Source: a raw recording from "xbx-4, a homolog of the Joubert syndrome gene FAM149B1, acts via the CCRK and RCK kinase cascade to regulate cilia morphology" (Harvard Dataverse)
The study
XBX-4 is the worm homolog of the Joubert syndrome protein FAM149B1. The authors filmed GFP-tagged XBX-4 in sensory cilia of live wild-type and dyf-18 mutant worms (DYF-18 is the CCRK kinase), in AWA, amphid and phasmid neurons, to make kymographs and measure particle velocities. All deposited recordings are included, both those used for kymographs and those filed as not moving or discarded, so particle movement should not be assumed.

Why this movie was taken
It is one of several recordings of phasmid cilia, in the tail, of dyf-18 mutants, with wild-type counterparts. Grey is GFP::XBX-4, expressed from the xbx-4 promoter (promoter and tag order inferred from the file name). Dendrites and tissue autofluorescence may also appear; no structure is labelled. Single plane, one channel (488 nm), 266 frames 0.301 s apart, 0 to 79.7 s; 512 x 512 px, 0.133 µm per pixel (field about 68 µm). No stimulus is recorded; age, immobilisation and orientation are unknown. Lightly smoothed, fixed contrast with gamma 0.5 (bright spots may clip), no bleach, drift or focus correction, so whole-sample shifts and focus changes are possible.

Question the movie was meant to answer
Where is GFP::XBX-4 in phasmid cilia of a dyf-18 mutant, and do any particles move along them, and if so how fast?

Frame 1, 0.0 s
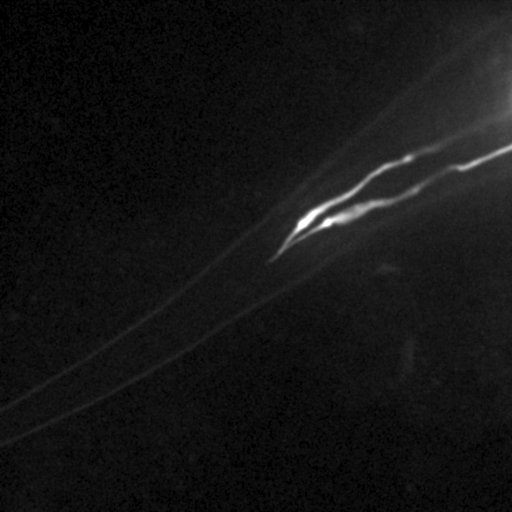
These are probably the two phasmid sensory neurons of one side, PHA and PHB, whose dendrites run rearward from cell bodies in the lumbar ganglion and each end in a cilium in a shared channel made by sheath and socket cells. The tail narrows away from the dendrites, its wall showing as faint lines. In worm cilia generally, kinesin-2 motors carry IFT trains from the base toward the tip and dynein returns them. The CCRK-family kinase DYF-18, with the MAK-like kinase DYF-5, helps control ciliary length and motor behaviour. Here DYF-18 is mutant, so the test is where GFP::XBX-4 settles and whether any of it still travels.

XBX-4 is present along both dendrites and concentrates in a bright swelling near each dendrite's end, probably the ciliary base and periciliary region. One neuron also has a broader, dimmer enlargement just before its bright spot. Beyond the swellings, weaker signal continues in two thin processes, probably the cilia, which converge and fade about 6–9 µm away, so some XBX-4 appears to get in. Without a base marker the boundary is uncertain, and the brightest spots may be clipped. One frame cannot show whether XBX-4 is moving, or whether this pattern differs from wild type.

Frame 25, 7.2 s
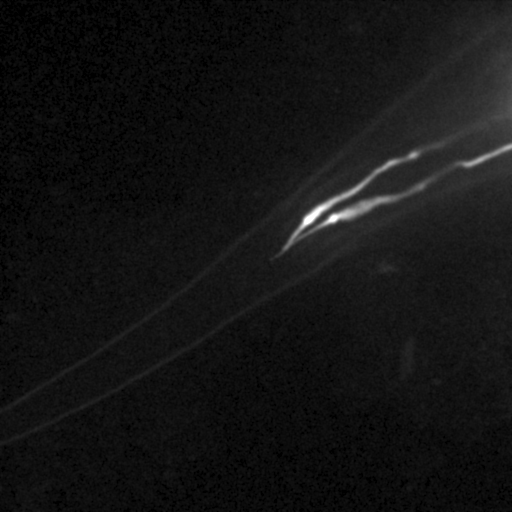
XBX-4 is already being carried outward inside a cilium while both phasmid neurons glide slowly headward. In the cilium with the nearer base, a pulse of XBX-4 leaves the base region and runs from about 2 to nearly 4 µm beyond it between 4 and 7 s, at roughly 0.6 µm/s relative to the base. This is faint against the standing ciliary signal, but it moves toward the tip, against the glide, as cargo on a kinesin-driven train would. In other worm cilia, outward IFT runs at about 0.75–0.8 µm/s in the middle segment [PMC3112216].

The neurons themselves shift by about 0.9 µm in 7 s (0.12 µm/s), with the dendrite bead and presumed bases moving together, so their displacement is not transport. The tail outline looks nearly still, but the motion runs almost parallel to it, so tissue sliding inside the cuticle and the whole tail slipping along its axis cannot yet be told apart. Any velocity must be measured relative to the moving base, because the glide would bias a fixed-line kymograph by about 0.1 µm/s.

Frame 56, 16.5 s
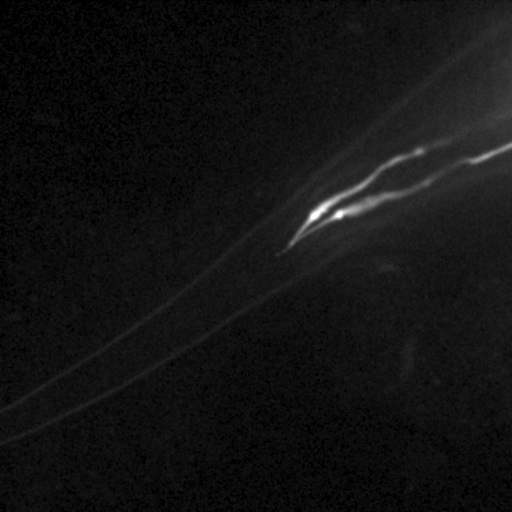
The cilium of the neuron with the broad enlargement now carries an XBX-4 particle outward: it moves from about 1.6 µm beyond its base at 9 s to about 3.6 µm at 14 s, roughly 0.4 µm/s, and is still heading for the point where the cilia converge. A second particle starts out in the neighbouring cilium at about 14 s. Both move relative to the bases and opposite to the body's glide, so they are transport and not drift. The speed is about half that of wild-type middle-segment IFT in other work [PMC3112216].

Meanwhile the two neurons keep gliding headward together, by about 1 µm in 9.3 s (0.1 µm/s), and XBX-4 stays concentrated at the same presumed bases, so the moving fraction is small compared with the standing pool. Beyond the convergence the signal is weaker and patchier, ending in a faint spot that keeps pace with the bases. This could be a small distal pool of XBX-4, but a slight tilt out of focus would look similar.

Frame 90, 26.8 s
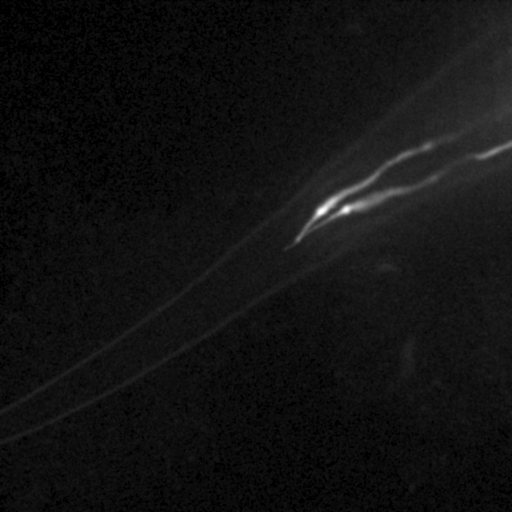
XBX-4 continues to travel outward in both cilia. The particle in the cilium with the nearer base advances from about 2.4 µm at 17 s to about 5 µm at 26 s, roughly 0.3 µm/s, and reaches the place where the ciliary signal drops sharply. The earlier particle in the other cilium passes about 5 µm at 18 s, and a new one leaves that base region at about 25 s. No comparable slow particle moves back toward a base; fast inward movement could be missed at this signal level. The presumed bases keep most of the XBX-4, so the cilia are probably supplied by a slow trickle from a large standing pool.

The neurons continue their shared headward glide, about 1.1 µm in 10.3 s, again near 0.1 µm/s. Faint patches outside the tail stay put, so if they lie in the mount, the worm is moving rather than the stage. Beyond the drop, XBX-4 forms a faint thread ending about 7 µm from the nearer base. Its end spot is less distinct but no weaker, so a small distal pool remains possible.

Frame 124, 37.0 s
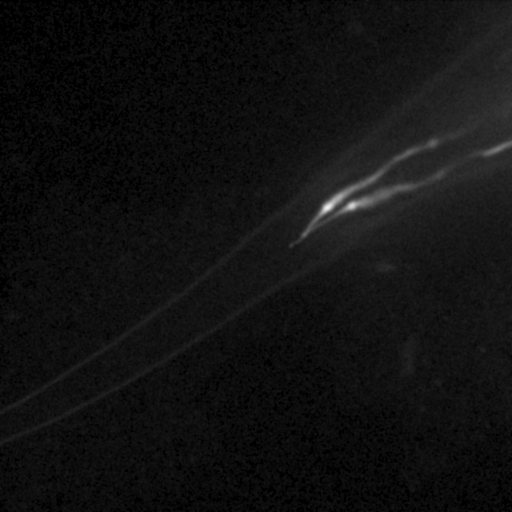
The cilium of the neuron with the broad enlargement delivers another XBX-4 particle outward, from about 2 µm beyond the base at the start of this interval to about 5 µm at 35.5 s, roughly 0.35 µm/s. That is slower even than the 0.55 µm/s reported for cilia driven by kinesin-II without OSM-3 [PMC3112216], so the particle may be on a slowed or frequently pausing train. The neurons themselves glide headward by about 0.85 µm in 10 s, a steady 0.08 µm/s, which has been subtracted from this speed.

The XBX-4 spot at the end of the distal thread brightens by about half near 36–37 s. XBX-4 carried to the sharp drop at 26 s could have crept on to this end, though it cannot be followed without a break, and a focus change is also possible.

Both bases look dimmer and softer. The dendrites have lost roughly 60% of their starting signal and tissue autofluorescence has fallen smoothly as well, so bleaching is substantial here, with some loss of focus added. XBX-4 leaving the bases for the tip is not needed to explain it.

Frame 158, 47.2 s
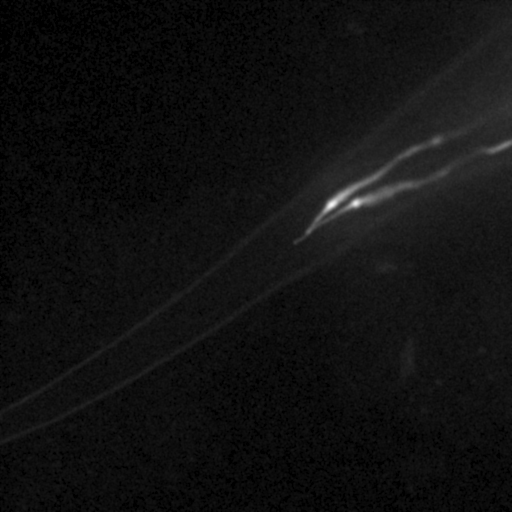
The phasmid neurons' headward glide is slowing: they move about 0.5–0.6 µm in 10 s, roughly 0.05 µm/s. XBX-4 keeps its layout relative to the bases, and no particle is clear enough to follow from base to tip in this interval, although earlier ones have shown that both cilia import it. A faint outward streak after 43 s in the cilium of the neuron with the enlargement is only a candidate.

Both presumed bases look compact and bright again because the neurons came back into focus abruptly at 43 s, within about half a second. XBX-4 could not arrive along dendrites, bases and cilia at once. The recovery is partial, with the dendrites still at only about 43% of their starting signal, so bleaching is real as well.

XBX-4 still drops abruptly near 4.5–5 µm beyond the nearer base, as it has since the start, leaving a thin, kinked distal stretch that ends at about 7 µm. Worm phasmid cilia have a doublet-microtubule middle segment and a thinner singlet distal segment, so this step might mark that transition, or simply where one cilium ends. The terminal spot flickers, so a steady tip pool is uncertain.

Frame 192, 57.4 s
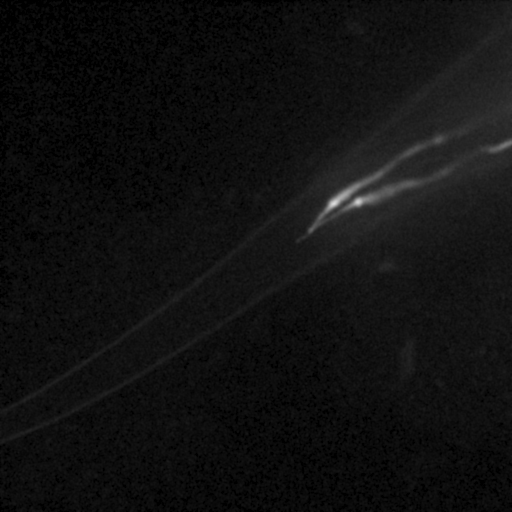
A new load of XBX-4 is setting out along the cilium with the nearer base: from about 55 s a faint particle emerges from the bright base region and lies 1.6–2 µm beyond it by 56–57 s, moving toward the tip. Its speed cannot yet be judged from so short a stretch. The whole-tail glide is now only about 0.3–0.4 µm in 10 s, roughly 0.04 µm/s, as expected if the tail is settling in its mount or a weak relaxation is ending, so outward movement stands out more easily.

XBX-4 keeps its abrupt drop beyond the convergence, marked by a small bright spot. The spot stays the same distance from the bases, so it probably sits at a fixed site, such as the tip of a shorter cilium or the end of a middle segment. XBX-4 particles have travelled toward this site, so they could pause or unload there. Beyond it, the distal stretch keeps its length but is fainter and its end less distinct. The bases dim slightly too, so focus or bleaching could account for this.

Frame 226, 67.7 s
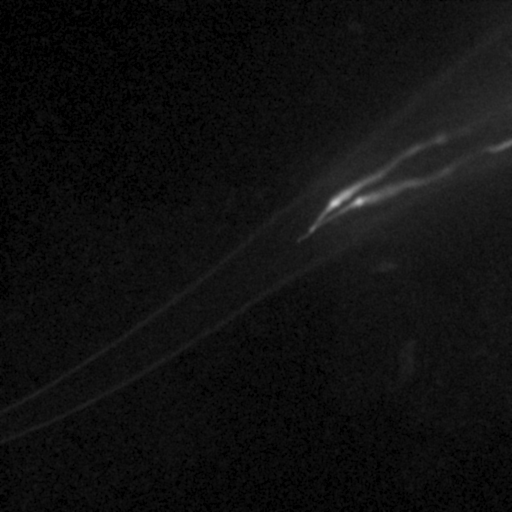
The XBX-4 particle travels the length of the proximal cilium in this interval, from about 2 µm beyond the nearer base to the sharp drop at nearly 5 µm, arriving at about 67 s. Its average speed is about 0.3 µm/s. The phasmid neurons have nearly come to rest, moving headward only about 0.17 µm in 10 s (under 0.02 µm/s), so drift cannot create this track. In other worm cilia, outward IFT runs at about 0.75–0.8 µm/s in the middle segment and 1.2 µm/s in the distal segment [PMC3112216]. XBX-4 here is therefore slower than a typical train, whether because the train is slow, pauses often, or XBX-4 repeatedly detaches.

The standing layout is unchanged: XBX-4 is richest at the presumed bases, drops about 4.6–5 µm beyond the nearer one and ends near 7 µm. The spot at the drop stays in place while the particle comes up to it, so it is probably a docking or turnaround site, or a cilium tip. The end of the distal stretch also brightens at about 67 s. This is too soon for the same particle at its earlier speed, so a faster final run or a focus change would be needed to link them.

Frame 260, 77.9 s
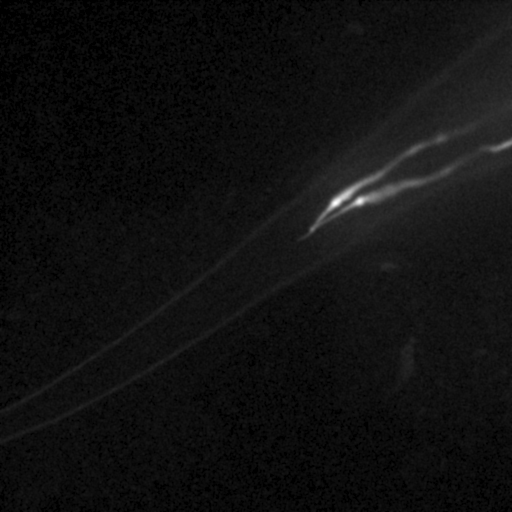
The phasmid neurons are almost at rest, shifting about 0.1 µm in 10 s, and XBX-4 still sits in the same places. A fainter particle may run outward in the cilium of the neuron with the enlargement between about 66 and 72 s, near 0.5 µm/s, but it is close to the limit of detection. The spot at the sharp drop keeps its site.

Dendrites, bases and proximal cilia brighten abruptly at 77 s, within about one frame. XBX-4 could not arrive everywhere at once. The tail's diffuse autofluorescence does not brighten with them, so the neurons have come back into focus and the illumination has probably not changed. Even then the dendrites reach only about 40% of their starting signal, so bleaching over the recording has been heavy.

The end of the distal stretch loses the brightness it had at 68 s, fading by about 75 s, and refocusing does not restore it. XBX-4 at the tip is therefore transient or lies in another focal plane, and a permanent tip pool is doubtful. XBX-4 is thus stably enriched at the presumed bases, with a smaller ciliary population part of which moves outward.

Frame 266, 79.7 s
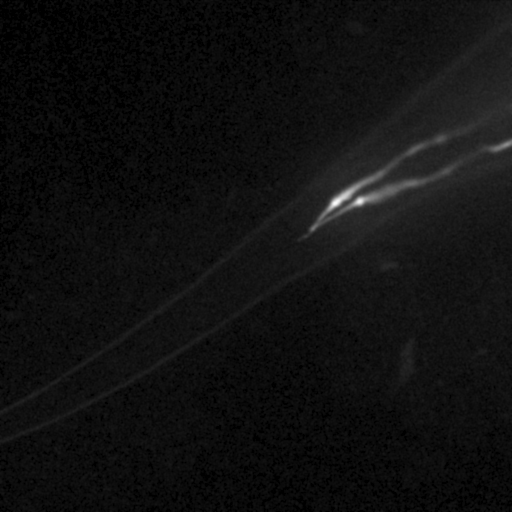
The two phasmid neurons are at rest relative to the tail, and XBX-4 has not visibly redistributed in this last 1.8 s. Both presumed bases and the convergence of the cilia stay in place, and the dendrites and bases keep most of their recent brightness.

The XBX-4 spot at the abrupt drop has stretched slightly toward the bases, and the thin distal stretch looks patchier, but its outer limit has not moved. At the 0.3–0.4 µm/s of the particles seen earlier, a load would cover only about 0.5–0.7 µm in this time. The peak of the spot stays where it was, so it is not itself moving along the cilium; a slow particle joining or leaving it could account for its changing shape, as could noise.

The movie therefore ends with XBX-4 enriched at the presumed bases and less abundant in the cilia, where some of it has been carried slowly outward. This recording alone cannot say whether losing DYF-18 caused that slowness.

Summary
Two phasmid neurons, probably PHA and PHB, each extend a dendrite toward the tail tip, ending in a thin cilium. In worm cilia generally, kinesin-2 and dynein move IFT trains between base and tip. DYF-18 helps activate the kinase DYF-5, and losing either lengthens cilia [PMC9391949]. In this dyf-18 mutant, XBX-4 lies along the dendrites, peaks at the presumed ciliary bases and continues more weakly into the cilia. This layout persists from 0 to 79.7 s. Within it, faint XBX-4 particles move slowly from base toward tip in both cilia.

Both neurons glided about 5 µm headward together, at roughly 0.1 µm/s until about 37 s, then slowed almost to rest by 78 s. The tapering tail outline narrowed at fixed places as this happened while patches in the mount stayed still, so the whole tail probably slipped along its axis. An abrupt drop in XBX-4 lay about 4.6–5 µm beyond the nearer base throughout, with signal ending near 7 µm. Bleaching was heavy: dendrite signal ended near 40% of its start even after refocusing. Sudden brightening at 43 and 77 s was a return to focus, not arrival of XBX-4.

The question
Largely answered. Localisation: XBX-4 is concentrated at the presumed bases, present in the dendrites and weaker in the cilia. Without a base marker, transition zone, basal body and periciliary membrane cannot be told apart.

Movement: yes, outward. Measured at full rate relative to the moving bases, the clearest particles ran at about 0.3 µm/s in the cilium with the nearer base (14–26 and 56–67 s) and just under 0.4 µm/s in the other (9–18 and 26–35 s). One early pulse (4–7 s) ran at about 0.6 µm/s. Outward movement exceeded inward movement well beyond chance in both cilia. The glide cannot explain it, because the particles moved the opposite way and one ran when the tail was nearly still. No inward particle of similar speed was found; retrograde IFT normally runs at about 1.1–1.3 µm/s [PMC3112216] and could have been missed. Outward speeds are mostly below the 0.75–0.8 µm/s typical of middle-segment IFT, and below the 0.55 µm/s of kinesin-II without OSM-3 [PMC3112216]. Two wild-type and two further dyf-18 recordings did not show equally clear slow tracks, so a dyf-18 effect is not established.

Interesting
1. XBX-4 moves at about half the usual IFT speed or less. Mutation of DYF-5 is reported to slow kinesin-2 motors [Burghoorn et al. 2007, cited in PMC11217292], so loss of its activator DYF-18 could do the same. XBX-4 that repeatedly detaches from normal trains would look similar. The movement is well supported, the cause open. Filming XBX-4 with an IFT marker in wild type and dyf-18 would separate these.

2. The bases are staggered by about 3 µm, and the spot at the drop lies about 4.7 µm from one base and 7.3 µm from the other. One cilium may end there while its neighbour continues alone, giving two cilia of similar length, around 7 µm. A doublet-to-singlet transition is an alternative. Particles travel up to this site, so it may be where XBX-4 unloads. Confidence is low to moderate; labelling PHA and PHB separately, with a ciliary membrane marker, would test it.

3. Only one neuron has a broad, dim XBX-4 enlargement before its base. It could be a dendritic swelling where membrane or ciliary cargo accumulates, or normal PHA/PHB asymmetry. Similar enlargements appear in other dyf-18 recordings, and another also shows the abrupt drop, but the sample is too small to call either a mutant trait. Compare wild type and dyf-18 with membrane and IFT markers, or by electron microscopy.

